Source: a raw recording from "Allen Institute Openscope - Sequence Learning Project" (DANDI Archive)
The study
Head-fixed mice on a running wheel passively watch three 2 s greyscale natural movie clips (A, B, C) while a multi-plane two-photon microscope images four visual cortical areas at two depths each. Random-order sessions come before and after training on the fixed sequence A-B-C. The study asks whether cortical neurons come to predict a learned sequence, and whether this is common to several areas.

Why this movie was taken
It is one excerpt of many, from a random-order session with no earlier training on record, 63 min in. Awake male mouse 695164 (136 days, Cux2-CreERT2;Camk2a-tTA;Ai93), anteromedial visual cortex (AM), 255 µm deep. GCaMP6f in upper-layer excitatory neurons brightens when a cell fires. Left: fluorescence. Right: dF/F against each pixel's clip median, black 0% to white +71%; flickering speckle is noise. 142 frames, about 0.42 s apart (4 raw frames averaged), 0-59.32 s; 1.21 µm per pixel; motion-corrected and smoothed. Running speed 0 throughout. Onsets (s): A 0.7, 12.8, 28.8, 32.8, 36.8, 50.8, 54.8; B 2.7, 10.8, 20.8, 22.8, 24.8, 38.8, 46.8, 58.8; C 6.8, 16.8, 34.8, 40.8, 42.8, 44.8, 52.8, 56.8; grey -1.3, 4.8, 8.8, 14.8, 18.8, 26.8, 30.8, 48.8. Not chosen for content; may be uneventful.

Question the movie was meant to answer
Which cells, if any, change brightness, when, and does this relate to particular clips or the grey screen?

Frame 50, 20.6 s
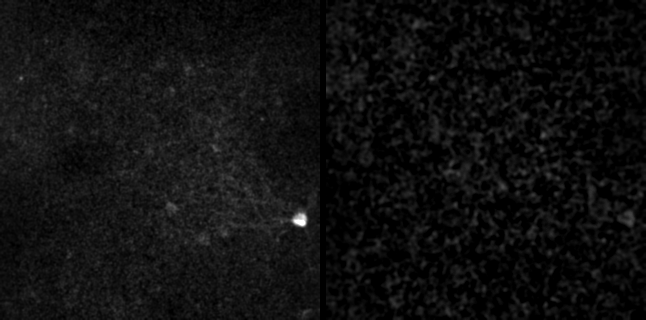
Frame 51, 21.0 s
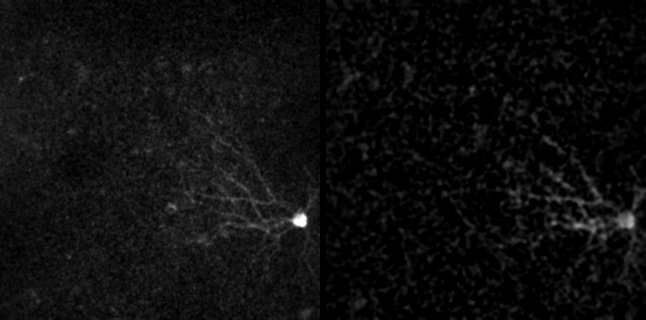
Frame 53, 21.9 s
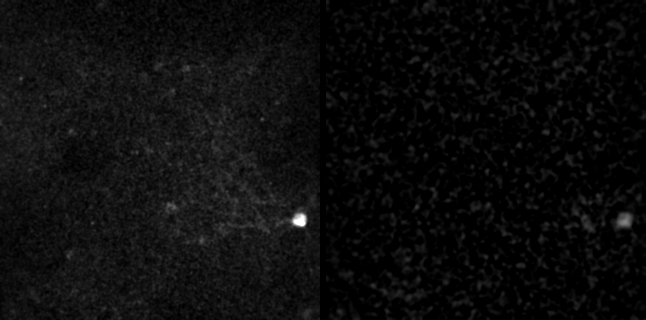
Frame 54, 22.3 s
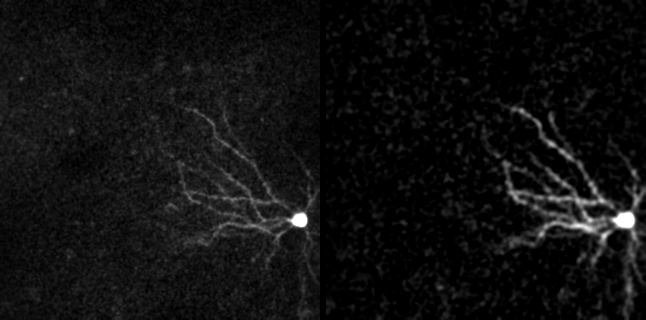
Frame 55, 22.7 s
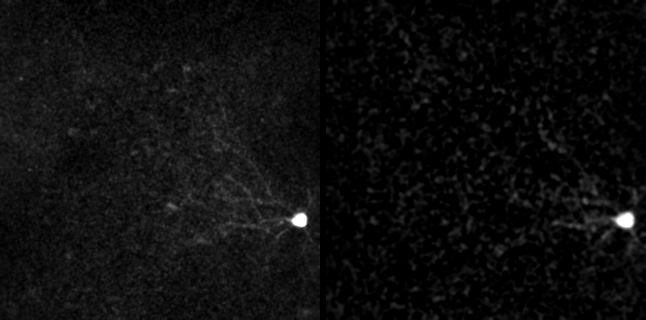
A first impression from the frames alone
One neuron bursts repeatedly with tree-wide calcium while the other somata stay mostly quiet. Seen: the soma and much of the visible tree light at 21.0, 22.3, 23.1, 26.1-26.5 and 27.3 s. No other soma clearly joins most of these bursts; only the patch and beaded process are active from about 26 s. The cell also has the highest resting fluorescence in the field. Known: epileptiform population events were reported in 1 of 7 mice of this genotype (PMC5604087, cited in the notes). Inference: this could be paroxysmal bursting limited to one cell, an over-expressing or unhealthy neuron, or strong but rare normal drive. A visual cause is weak: the soma was already slightly raised at 20.2-20.6 s, before B, and the B clips at 38.8 and 46.8 s left no visible tail.

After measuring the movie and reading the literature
One very bright neuron flares repeatedly for seven seconds
For about seven seconds one unusually bright nerve cell in a resting mouse's visual cortex flared five times with all its visible branches lighting together, while the surrounding tissue showed no seizure-like event; what set it off cannot be told from one minute of recording.

Not tested, because the clip does not allow it: spikes themselves, where they start, nuclear filling (the soma is saturated), pupil, other planes, and the rest of the session. What follows is one cell and one episode in 59 s.

A motionless mouse watched short clips while one neuron at the edge of an AM plane flared five times between 21.0 and 27.8 s. The first reader's observation holds. The visible tree rises by up to 55% against 1.1% quiet noise; 11 of 11 branch parcels have their main peaks in the same frames. A mask taken only from the cell's shape six days later picks the same ten frames, and all five peaks survive leave-one-out masks. Dendrites empty within one 0.42 s frame; the soma takes about a second.

Processing cannot easily produce this. Four raw frames are averaged and smoothed, so separate spikes may merge into one 'burst' and peak times are uncertain by a frame; smoothing spreads glow over a pixel or two, but the tissue between branches rises far less. Display clipping hides somatic amplitude. The excerpt decides how rare the episode looks.

The interpretation is only partly supported. A seizure-like population event is disfavoured: neuropil stays within 1% at every peak, although it touches +2.6% one frame before the first; published aberrant events appear in the field mean. Pathology of this cell alone lacks positive evidence; six days later it is intact and quiet.

The reader dismissed a visual cause too firmly. Eight of ten active frames lie in B slots (shuffle p = 0.032), but allowing any stimulus gives 0.12, and the three B slots with events, of eight, form one consecutive run. Drive by B can be neither claimed nor excluded. Ten later Bs gave nothing, in a mostly running mouse.

The patch and beaded process are probably one separate structure: they fire together at 2.5-5 s with the neuron silent and correlate 0.95 six days later.

Comparable multi-branch flashes occur in one of five other movies, three of three passing an independent mask. Brightness alone does not explain visibility: 8 of 10 bright bodies show no standout tree event.

The likely reading, inferred, is ordinary strong firing invading the dendrites, as reported for layer 5 cells in PMC6974354. Nothing beyond another example is new. The decisive test is the full-session trace aligned to repeated versus single Bs, with pupil and the other planes.

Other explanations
(a) Drive by clip B, or by B repeated: about 25%, may coexist with the main reading. For: 8 of 10 active frames lie inside B slots; slot-label shuffle p = 0.032 for B, circular shift p = 0.014-0.035 over three windows. Against: p = 0.12 once any stimulus is allowed; only 3 of 8 B slots have an event and all 3 are consecutive, so effectively n = 1 (the last B is cut off after 0.5 s); the largest peak but one is 0.55 s into grey; 10 B presentations six days later average -0.001 +/- 0.002, in a mostly running mouse.
(b) Epileptiform population event: about 3%. Published events are seen in the whole-field mean and typically absent from visual cortex; neuropil is within 1% at all tree peaks, though +2.6% at 20.61 s. Very brief events and other planes are untested.
(c) Pathology limited to this cell: about 15%. For: very bright, nuclear region not empty. Against: bright crescent with dimmer zone and intact dendrites persist over six days, and it is then quiet. Nuclear filling cannot be decided because the crescent is saturated.
(d) Motion, focus, splice: under 2%.
(e) Shared drive with the patch/beaded structure at 26-28.6 s: possible; that structure also fires without the neuron. Against independence: tree correlates 0.5 with it six days later, at amplitudes of 0.02 or less.

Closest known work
Nearest: PMC6974354 (opened in passages): awake V1, layer 5; widespread apical transients coupled to the soma, slower kinetics in soma. Same: whole-tree events with soma, kinetic difference. Differs: layer 5 apical tuft, V1, sparse labelling. Left as new: only one example in an AM cell at 255 um, not a new phenomenon.
PMC5604087 (passages): 1 of 7 mice of this genotype with field-wide events; here confined to one cell.
PMC7459331 (passages): sparse layer 2/3 cells with high-rate bursts to a learned sound, patch-verified; here no learning and no electrical record.
PMC8397750 (passages): sparse stochastic V1 episodes locked to movie time; locking not shown here.
PMC9233502 (passages): layer 2/3 tuft and basal dendrites, anaesthetised auditory cortex; sister tuft branches usually similar.

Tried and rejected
Motion, focus, splice and display explanations; mask circularity; field-wide event; beaded process as this cell's own axon (fires while the soma is silent); branch-specific spikes (11 of 11 parcels co-peak); a response to every B (3 of 8); brightness as a sufficient reason for a visible tree (2 of 10 bright bodies). An automated ROI count suggesting more off-tree activity in the episode (0.078 versus 0.019) was set aside because the ROIs listed at the peaks include pieces of the tree and places it overlaps. Neurite scores of dim bodies next to the tree were discounted because the annulus contains the tree.

